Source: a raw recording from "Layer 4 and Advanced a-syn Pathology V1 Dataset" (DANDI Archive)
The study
Alpha-synuclein preformed fibrils, which seed Lewy-like aggregates, were injected into mouse primary visual cortex (V1), and neuronal calcium was imaged there in vivo, in layer 4 at 3-6 months and at an advanced stage (11-13 months) in Thy1-jRGECO1a mice.

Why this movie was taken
It is one of many runs, spontaneous or with visual stimulation, collected to follow V1 activity. This is a spontaneous run in live Thy1-jRGECO1a mouse 1222, 11 months after injection; the file does not say whether it got fibrils or was a control. Two-photon imaging of jRGECO1a, a red calcium indicator in excitatory neurons that brightens when they fire; it does not label aggregates. Left: fluorescence, fixed contrast. Right: same field, dF/F above each pixel's 30th percentile in this clip, 0% (black) to +57% (white); fine speckle is noise, embossed edges are tissue motion. Imaged at 10 Hz; 4 raw frames averaged, so 0.4 s per frame, 150 frames, 0-59.6 s (raw frames 602-1201 of 3000). Rigidly aligned and smoothed in time and space, so brief events are blurred. Spatial scale not recorded; the picture may be rotated or mirrored. The excerpt was not chosen for its content and may be uneventful.

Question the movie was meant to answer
What spontaneous calcium activity, if any, occurs in this field, where, and when?

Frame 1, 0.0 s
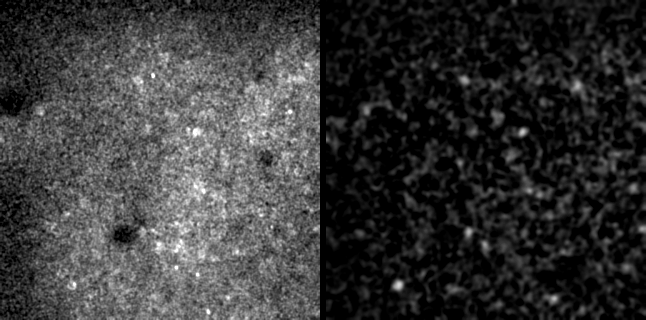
This is a patch of mouse V1 in vivo, where excitatory neurons carrying jRGECO1a sit in a dense neuropil of dendrites and axons. When a neuron fires, voltage-gated channels admit calcium, the indicator binds it and brightens within tens of milliseconds, and the signal then decays as calcium is removed, with half-decay times of about 110-180 ms in V1 neurons of anaesthetised Thy1-jRGECO1a mice [PMC6181368]. A signal lasting a second or more therefore probably needs repeated spikes. Without a stimulus, firing reflects recurrent cortical and thalamic drive and the animal's state. The study asks whether seeded alpha-synuclein pathology alters this activity; aggregates are unlabelled, and this mouse's treatment is not given.

At the start, the network looks mostly quiet, with a few compact sites above their own baseline. The clearest lies near the lower left and coincides with a small, ring-like profile in the fluorescence image, probably a soma with a dim nucleus. Another coincides with a bright structure near the centre, and weaker ones lie beside the large dark hole, probably a blood vessel, which excludes the indicator. The diffuse glow is mainly neuropil, and the tiny intense puncta may be processes or indicator accumulated in lysosomes, which these mice show [PMC6181368]. One frame cannot show whether these sites are rising or decaying, and no field-wide synchronous event is evident.

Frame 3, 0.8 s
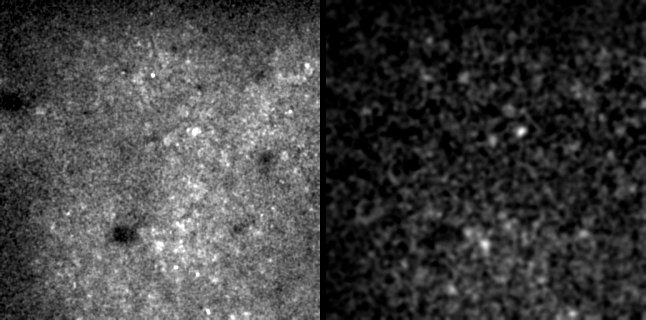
Activity in this patch is mostly sparse and cell-specific, though the surrounding tissue brightens with it for a moment. The probable soma at the lower left has lost about half its signal by 0.4 s and is indistinguishable from background at 0.8 s. That fits the tail of a calcium transient, as pumps and exchangers clear calcium and jRGECO1a unbinds it.

Beside the vessel, the lower of two neighbouring sites brightens by 0.4 s and remains raised, probably after one or more spikes, while its neighbour fades. The central structure strengthens through 0.8 s, which suggests continued firing because the indicator would otherwise have decayed, and a weaker site appears next to it.

The neuropil also rises, to about 6% above baseline on average and about 12% toward the lower right at 0.8 s. This is wider than the vessel-side pair and probably reflects shared synaptic input to many axons and dendrites. The vessels and fixed puncta stay in view, so a change of focus is not needed to explain the soma's fading.

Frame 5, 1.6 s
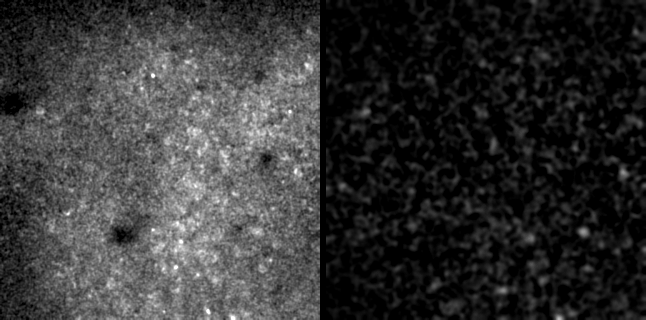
The patch is returning toward baseline as calcium is cleared from the sites that were active, while one or two other sites take over. The lower vessel-side site drops sharply by 1.2 s, and the neuropil rise around it subsides too, from about 6% above baseline to 1% by 1.6 s, consistent with a brief shared input ending. The central structure dims at 1.2 s and is nearly lost in the background by 1.6 s. Its neighbour lasts through 1.2 s and then fades, so the central elevation was transient rather than sustained.

Meanwhile, a compact site to the right of the vessel, weak at 0.8 s, brightens at 1.2 s and is weaker at 1.6 s, probably a soma or process after a brief burst. Another appears near the right edge at 1.6 s, matching a brightened spot in the fluorescence. This staggered timing shows that single cells or processes keep their own courses even as the background input fades. Fixed landmarks stay in view, so these losses and gains are better explained by calcium than by focus.

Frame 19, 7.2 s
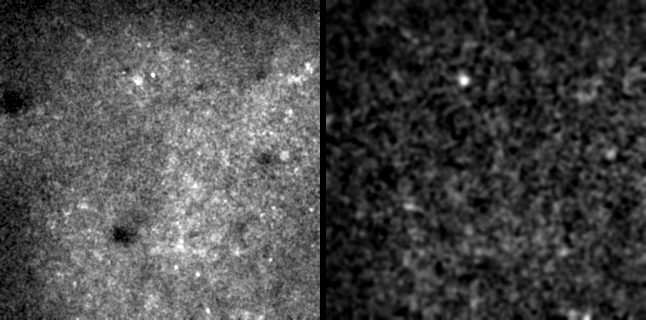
Two neighbouring sites now produce the strongest activity so far, an upper one and, just below it, the central structure that was active at the start. Both are bright at 2.4 s, but the lower has almost returned to baseline at 3.6 s while the upper stays high. The lower is bright again at 4.4 s and still strong at 5.2 s, when the upper has faded, and both strong signals are gone by 6.4 s. This independent timing suggests two cells or processes with partly shared input. The upper's persistence probably reflects repeated spiking, and the lower's return a second burst that reloads calcium after clearance.

A weaker site in the lower right stays raised from 3.6 to 5.2 s. Another, left of the pair, is faint at 6.4 s and clearly brighter at 7.2 s, while a compact site appears beside the small dark, probable vessel on the right.

At 7.2 s the neuropil brightens through the whole patch, reaching about 9% above baseline on average and 6-11% in every region within 0.8 s. Such a broad, fast rise suggests shared input to many axons and dendrites. A plain change in illumination is unlikely, because the fixed puncta do not brighten against their surroundings. Compact sites have not yet joined it in numbers.

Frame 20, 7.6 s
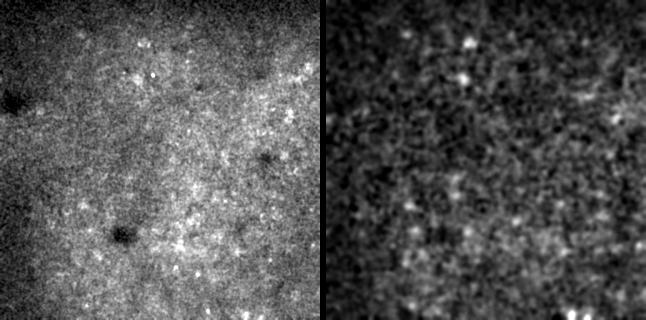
The network is now becoming coordinated: within 0.4 s many separate sites brighten together while the neuropil rise strengthens across the whole patch, to about 13% above baseline. It reaches about 17% in the lower right and 8% where it is weakest, near the upper left. A compact site appears just above the one active at 7.2 s, which stays high but dims slightly. Others come up near the upper left, along the right side, on both sides of the large vessel and across the tissue to its right. Two sites at the bottom edge, already raised at 7.2 s, become stronger.

Near-simultaneous recruitment on top of diffuse brightening suggests a shared volley of input, probably recurrent or thalamic, or a change in the animal's state, with calcium entering axons and dendrites as some cells spike. This confirms that the rise seen at 7.2 s was the start of a field-wide event.

Recruitment of compact sites is still partial, and the site beside the small vessel fades. That vessel's profile narrows slightly, so a little axial motion may accompany the event. The large vessel and fixed puncta remain in place, however, and the vessel interiors brighten less than the tissue around them, which favours calcium in the neuropil.

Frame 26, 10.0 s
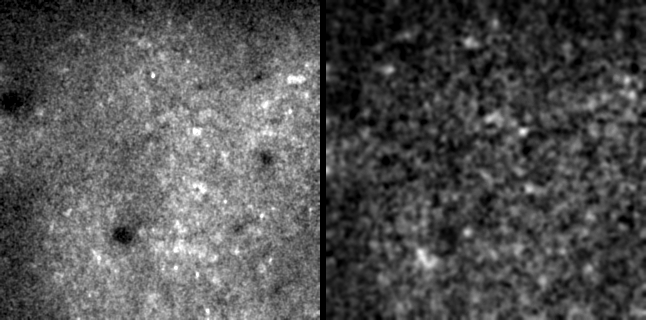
The shared rise has become a sustained field-wide event. From 7.6 to 10.0 s the neuropil holds about 11-13% above baseline, strongest toward the lower right at 17-18% and weakest near the upper left. A plateau far longer than jRGECO1a's decay means that axons and dendrites keep being driven, probably by recurrent or thalamic input or a raised arousal state.

Within it, recruited sites follow different courses. The uppermost site peaks around 8.4-8.8 s and then declines gradually to a weak remnant, and the one just right of the large vessel peaks near 9.2 s before weakening, so their spiking probably tapers rather than stopping at once. Below and left of that vessel, a hooked structure strengthens by 8.4 s and is still raised at 10.0 s, probably a dendrite or part of a soma under continuing input. Two lower-right sites come up around 8.4 s as the bottom-edge pair fades. A central site comes up at 9.2 s and weakens, and at 10.0 s a pair appears above it. Common input thus seems to set the background while single cells join and leave it.

Fixed vessels and puncta stay recognisable throughout. A slight axial shift may alter some outlines, but it does not explain such a rise.

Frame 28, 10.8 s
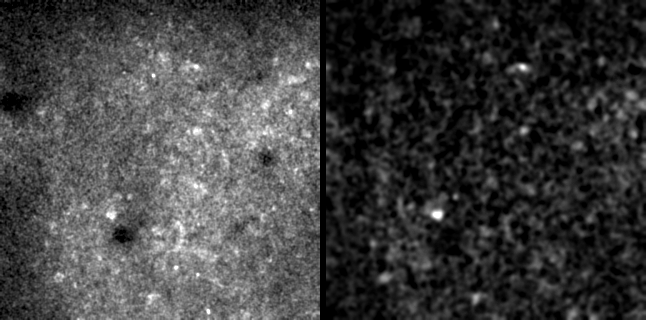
The field-wide event is ending, and one new site fires strongly as the surrounding tissue quiets. The neuropil signal falls from about 13% above baseline at 10.0 s to about 6% at 10.8 s across the whole patch, as expected when a shared drive stops and calcium is cleared from axons and dendrites.

A compact structure just above and left of the large vessel is near baseline at 10.0 s, bright at 10.4 s and brighter still at 10.8 s. A matching bright spot emerges in the fluorescence, so this is probably a soma or thick process whose spiking loads calcium faster than it is cleared. A weaker site near the lower left also comes up at 10.4 s and persists, over a ring-like profile close to, but distinct from, the soma active at the start.

Meanwhile the hooked structure and the site right of the vessel decay along with the shared signal. The lower of the central pair, which is the central structure active earlier, peaks at 10.4 s and then drops. An elongated site appears in the upper middle. These late bursts, rising while the neuropil falls, are probably driven separately from the event.

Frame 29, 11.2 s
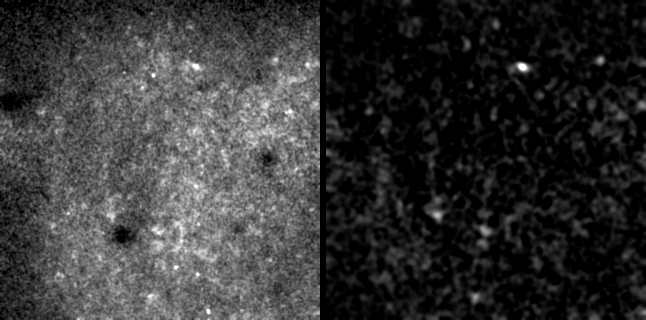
The field-wide event is over: the neuropil is back within about 1% of baseline, after some 3.5 s above half its peak, while a few cells stay active. Activity moves from the site beside the large vessel to one in the upper middle. The vessel-side site falls from its peak at 10.8 s and its bright spot in the fluorescence dims too. This suggests that firing stopped and calcium was cleared, since jRGECO1a's half-decay in these mice is short enough for a fall this fast [PMC6181368].

The upper-middle structure instead becomes brighter and more compact, with a brighter fluorescent spot to match, which favours continued spiking in a soma or thick process. A compact site toward the upper right and a close pair just right of the vessel also come up, while the central and lower-left sites fade.

These sites outlast or follow the loss of shared signal, so local firing does not depend on the network-wide drive that has just ended.

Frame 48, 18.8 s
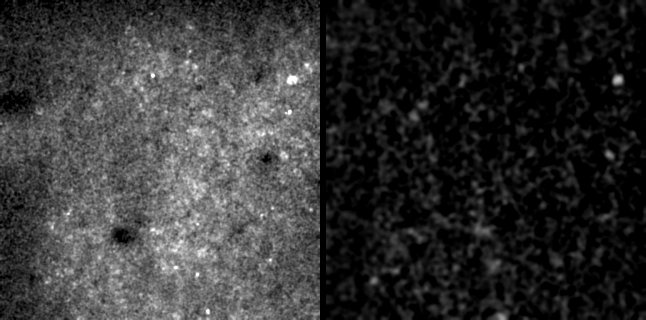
Spontaneous firing clusters in the upper right of the patch, fades to a near-silent network, then partly resumes. The upper-middle site is only a remnant by 12.4 s, as calcium clears, while a site just below it lights up, the upper member of the pair active at 2.4-4.4 s. By 13.6 s an upper-right structure and a site above the small vessel are strong. At 15.2 s the vessel site has faded, the upper-right one persists, and others are active below it, toward the centre and right of the large vessel. This relay resembles sparse, cell-by-cell spiking with perhaps some shared local drive, and the neuropil stays within about 2% of baseline throughout.

At 16.4 s nearly everything is near baseline, probably a lull in recurrent or thalamic input. A single upper-middle site is active at 17.6 s. By 18.8 s the upper-right structure is bright again, alongside a weaker site right of the small vessel, suggesting repeated bursts in one cell or process. Vessels and fixed puncta hold steady across this interval, so its coming and going is activity rather than focus.

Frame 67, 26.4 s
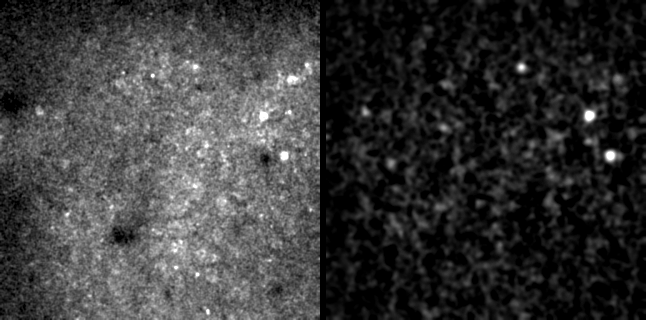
Firing passes from one upper-right cell or process to a lull, then to a few sites that become active together. The upper-right structure strengthens to a plateau at 20.0-20.8 s, is still strong at 21.2 s and is only a remnant by 22.4 s, which fits a train of spikes followed by calcium clearance. Vessels and puncta stay recognisable meanwhile, so this transient is activity.

An upper-middle site fires briefly near 23.2 s, together with a small site just above the large vessel, and both weaken as the patch becomes almost silent at 24.0-24.4 s. The upper-middle site then recovers and is stronger again by 26.4 s, probably as repeated spikes add calcium faster than it is removed. Between 25.2 and 26.4 s, two much stronger sites appear above and to the right of the small vessel, each matched by a bright fluorescent body. The right one was weakly active at 7.2 and 18.8 s. The upper one lies a little above the site that fired at 13.6 s, so it is probably a different cell or process. Their joint onset, with a faint neuropil rise of 2-3% and weaker sites toward the left, hints at shared input, though most of the field is not strongly recruited.

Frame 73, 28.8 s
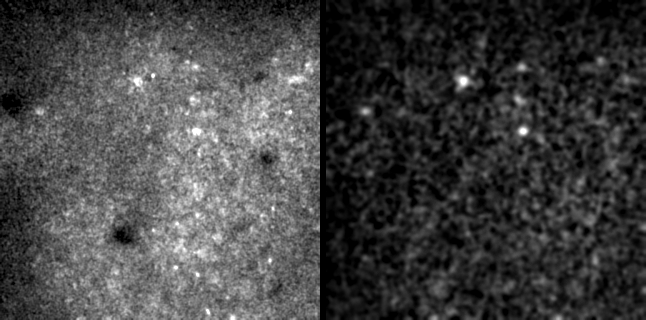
The paired sites near the small vessel stop firing nearly together, while the upper-middle cell or process continues and activity then passes to other sites. The pair stays strong to 26.8 s, drops sharply at 27.2 s and is lost by about 28.0 s. Their matched onset and decay support the shared input suggested earlier, with calcium cleared once spiking stops. The upper-middle site instead peaks around 27.2-27.6 s and fades to a weak remnant by 28.8 s, so its drive is at least partly separate.

A site to its left is faint at 28.0 s, then strong at 28.4 and 28.8 s, with a matching fluorescent body, probably a soma or thick process in a new burst. Another lights up below the upper-middle site at 28.8 s, with a weaker one between them.

The neuropil signal dips around 27.2-27.6 s and rises broadly at 28.4-28.8 s, perhaps from renewed shared input. A slight focal or brightness change is also possible, as the small vessel's outline broadens and a dark spot above it sharpens.

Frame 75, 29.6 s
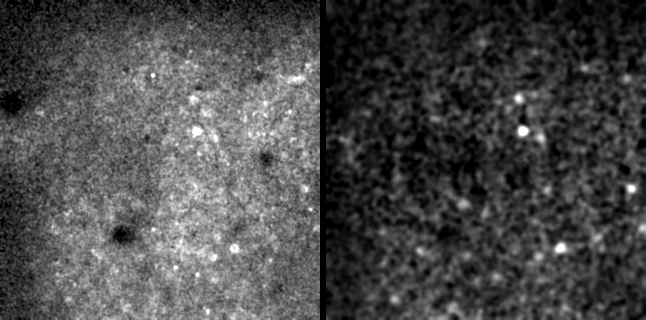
A second field-wide rise is building: the neuropil climbs from about 7% above baseline at 28.8 s to 10% at 29.6 s, in every region and up to 15% toward the lower right, while active sites multiply. Many axons and dendrites are probably receiving shared input, as in the event at 7.2-10.8 s, but this one builds more slowly.

The upper-left cell or process strong at 28.8 s falls sharply by 29.2 s and is near background by 29.6 s, along with its fluorescent body, as expected once firing stops and jRGECO1a decays. The site below the upper-middle one, which is the central structure, strengthens and holds through 29.6 s, probably as repeated spikes keep calcium entry at or above clearance. The weaker site above it brightens sharply at 29.2 s, together with a wedge-shaped structure beside it, perhaps a dendrite, and both then dim slightly. Their overlap suggests shared local input, though their different time courses argue against one common burst.

By 29.6 s, strong signals appear at the lower right, over a small ring-like probable soma, and below the small vessel near the right edge. They join while the neuropil rises, so the shared drive probably recruits them. A slight axial shift may accompany the rise, but the vessels and fixed puncta remain in view.

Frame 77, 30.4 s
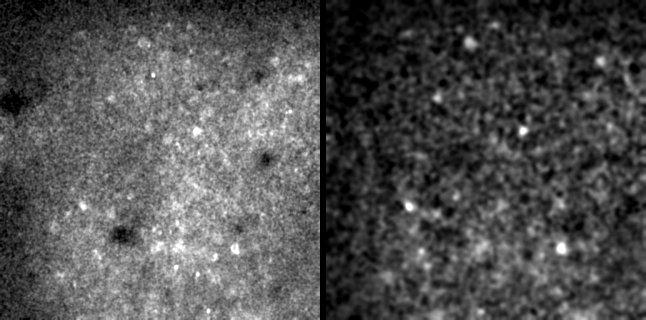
The second field-wide event reaches its height, with the neuropil about 12% above baseline overall and nearly 19% toward the lower right. This resembles the first event in size and in regional pattern, and again a scattered set of sites comes up with it.

Several of those sites also fired in the first event: a ring-like probable soma at the top, one at the upper left, and one to the left of and above the large vessel. The last is separate from the structure closer to the vessel that fired at 10.8 s. A site at the upper right, active at 11.2 s, returns too. The shared drive may therefore favour a recurring set of cells, though a repeated small shift in imaging depth could also bring the same ones into view.

The central group ends unevenly meanwhile. The site above the central structure and the wedge beside it drop to near background by 30.0 s, consistent with some common input or one connected process. The central structure stays strong at 30.0 s and then begins to dim as calcium clearance outpaces its spiking. The lower-right probable soma stays bright throughout, so its 29.6 s appearance was real firing, while the site near the right edge fades.

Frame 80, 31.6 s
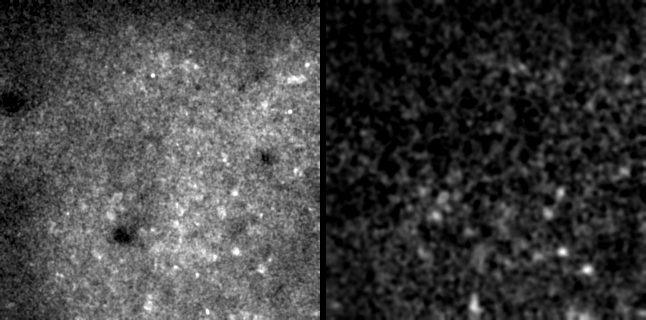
The second field-wide event ends, and activity settles into a few cells or processes in the lower half. The neuropil holds about 10-12% above baseline to 31.2 s and then drops to about 6% at 31.6 s in all regions, as expected when shared drive stops and calcium is cleared from axons and dendrites.

The central structure dims by 30.8 s and is near background at 31.2 s, and the top ring-like soma fades as well. The site left of and above the large vessel stays strong through 30.8 s, then falls to background by 31.6 s. The structure nearer the vessel, which fired at 10.8 s, rises modestly and lasts to 31.6 s. Right of that vessel, the bright neuropil sharpens into a distinct site at 30.8 s and then decays, probably a short local burst.

At 31.2 s, a close pair, a site lower right of the persistent probable soma and an elongated bottom-edge structure, perhaps a dendrite, are raised together. The pair dims by 31.6 s while the others hold. They come up before the shared signal falls and partly outlast it, so the event probably helped recruit them while continued spiking sustains some.

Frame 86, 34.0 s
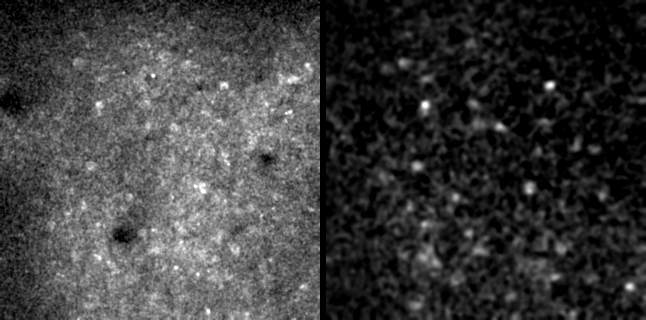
One cell or process in the upper right fires another strong burst as the lower-field sites wind down, and then the network brightens a third time. The upper-right structure rises at 32.0 s, is very bright from 32.4 to 33.2 s and is close to baseline by 34.0 s. Its fluorescent body stays bright, so repeated spiking explains this better than focus.

The neuropil climbs again from about 2% above baseline at 32.0 s to nearly 7% at 33.6 s and is already falling at 34.0 s. This rise is smaller and briefer than the two before it, and probably reflects another pulse of shared input.

The lower-right probable soma and the elongated bottom-edge structure weaken by 33.6 s, as clearance outpaces their firing. Sites just right of the large vessel and in the upper middle peak around 32.8-33.2 s and then weaken, while an upper-left one keeps strengthening. These overlapping but unequal courses suggest partly shared input.

At 34.0 s, compact sites are active together in the upper field, centre, left and lower-right corner, just after the neuropil peak, which supports shared drive. New ring-like profiles emerge in the fluorescence over some of them, as expected for somata filling with calcium, though a slight focal shift could add to that.

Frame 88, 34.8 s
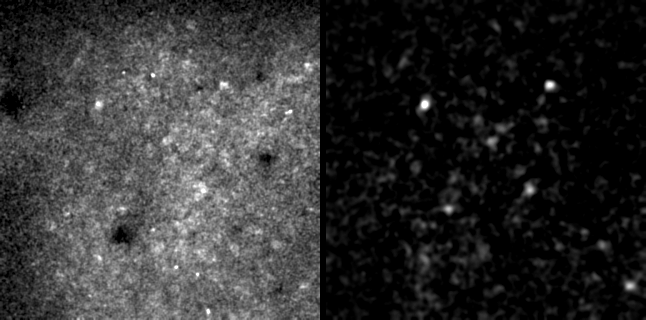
Activity narrows to a few persistent cells or processes as the surrounding tissue quiets. The upper-left site strengthens further and the one in the upper field stays strong, both over bright fluorescent bodies that remain in view, so continued spiking probably keeps calcium entry at or above clearance. The central site peaks at 34.4 s and then dims, and the lower-right corner site also weakens slightly by 34.8 s, suggesting their bursts are ending.

Just above the large vessel, a site rises through 34.4 s and is compact and bright by 34.8 s, probably a new burst. Another appears in the upper middle at 34.8 s as its neighbour above fades.

Neuropil signal falls broadly over the same 0.8 s, so any shared drive at 34.0 s was brief or weak, though a general brightness change could contribute. The left site fades together with its ring-like profile, so focal shift remains plausible there, but the persistent sites are better explained by firing.

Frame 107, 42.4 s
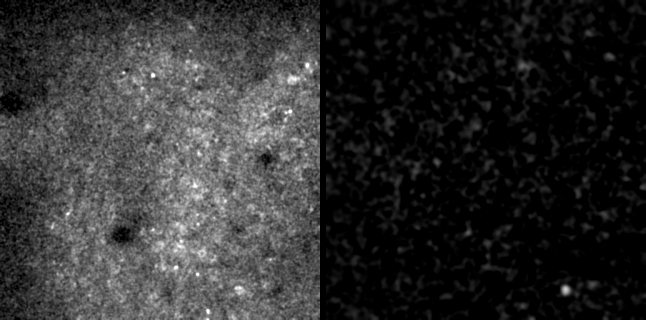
The network falls into sparser firing dominated by a few cells or processes that burst in turn, then is nearly silent by 42.4 s. The upper-left and upper-field sites that had looked persistent are at baseline by 36.0 s, so their bursts ended and calcium was cleared. Other sites take over: one between the upper field and the centre is strong at 36.0 s, one in the upper middle peaks near 36.4 s, and one at the lower right is raised at both 36.0 and 37.2 s.

The central structure, active many times before, is raised at 37.2 s, strong near 38.0 s, near baseline at 40.0 s and bright again at 41.2 s, each time with a brightened fluorescent body. This suggests separate spike bursts in the same cell. The upper-right structure bursts at 40.0 s, weakens by 41.2 s and is near baseline by 42.4 s, while its fluorescent body and the small vessel stay visible, which favours activity over focus.

The two overlap at about 40.8-41.6 s but start and stop at different times, giving little sign of shared drive, and the neuropil stays within about 3% of baseline. At 42.4 s only one lower-right site is clearly active, over a bright fluorescent body, probably reflecting a lull in input.

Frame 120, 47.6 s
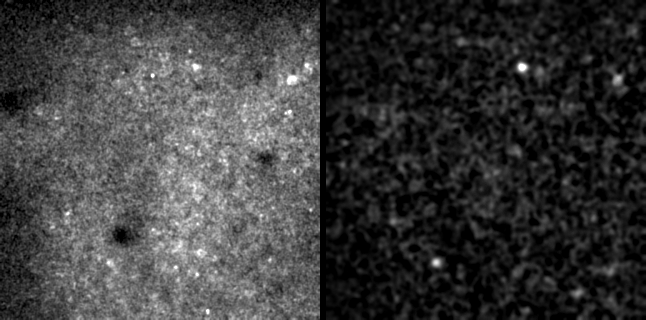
The network stays mostly silent, broken by a brief joint activation and then a fresh start in a few cells or processes. The lower-right site is lost by 43.2 s, leaving the upper-right structure modestly raised. At 44.0 s, sites above and to the right of the small vessel brighten together over bright fluorescent bodies, with weaker ones at the upper left and bottom edge and a faint neuropil rise. These vessel-side sites match the pair active together at 26.0-26.8 s, strengthening the case for common input. All have faded by 44.8 s, and the patch is at its quietest around 45-46 s, with no compact site standing out.

At 46.8 s the upper-middle site that fired at 11.2 s and again around 27 s becomes active and strengthens by 47.6 s. It is separate from the central structure that burst at 37-41 s. A small site at the lower left is raised at 46.8 s and fades, while another, nearer the large vessel and below and left of it, comes up by 47.2 s and is strong at 47.6 s. The upper-right structure returns modestly, and a site right of the small vessel fades. The neuropil rises about 4% above baseline, a small increase that hints at returning shared drive, though a general brightness change could contribute.

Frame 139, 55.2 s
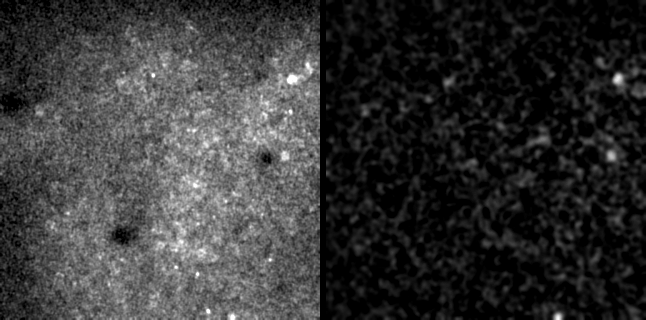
The hint of shared drive at 47.6 s comes to nothing: the patch falls nearly silent, then a few cells or processes fire one after another. By 48.8 s the upper-middle site, the one below the large vessel and the upper-right structure have all faded and neuropil signal is low, as expected if input waned and calcium was cleared. A site right of the large vessel is active then, over a bright fluorescent body, and leaves a weak remnant at 50.0 s.

Just above the small vessel, a compact site is strong at 52.8 s, probably a brief spike burst, and is lost by 54.0 s. The site right of that vessel is quiet then but raised at 55.2 s, when the first is silent. If these are the earlier pair, their common input is only intermittent and each can fire alone.

The upper-right structure is bright again at 55.2 s, alongside a bottom-edge site. The small vessel sharpens in the same frame, so a slight focal shift may add to these gains.

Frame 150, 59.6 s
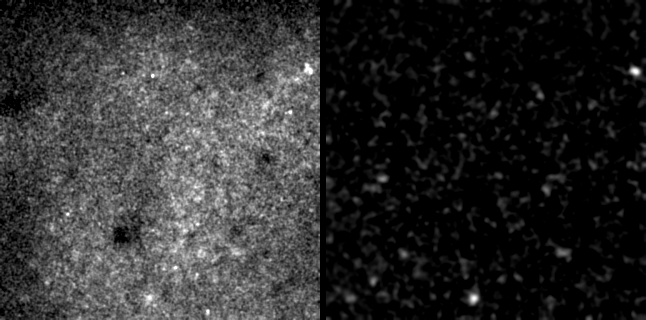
Sparse firing continues to the end as a relay between single cells or processes. The site right of the small vessel peaks around 55.6-56.0 s and is lost by 56.8 s, and its partner above the vessel rises weakly with it. A site at the lower right of the large vessel climbs to a peak around 56.4-56.8 s and is weak by 57.6 s. The central structure is also very bright at 56.8 s but declines more slowly, leaving a remnant at 58.8 s, which suggests longer spiking before calcium clearance takes over. Its up-left neighbour, faint at 57.6-58.0 s, strengthens as it fades.

The faint neuropil rise, about 4% at 56.8 s, falls below baseline by 58.0 s, so any shared input was brief, though a brightness change could contribute. At 59.6 s a bottom-field site, weak at 58.8 s, and one at the far upper right are strong over bright fluorescent bodies. The latter lies beside the upper-right structure active at 55.2 s, so earlier bursts there may have come from more than one cell or process.

Nothing in this last stretch approaches the field-wide rises of 7.2-10.8 and 28.4-31.6 s, so the network ends the minute in its sparse, asynchronous mode.

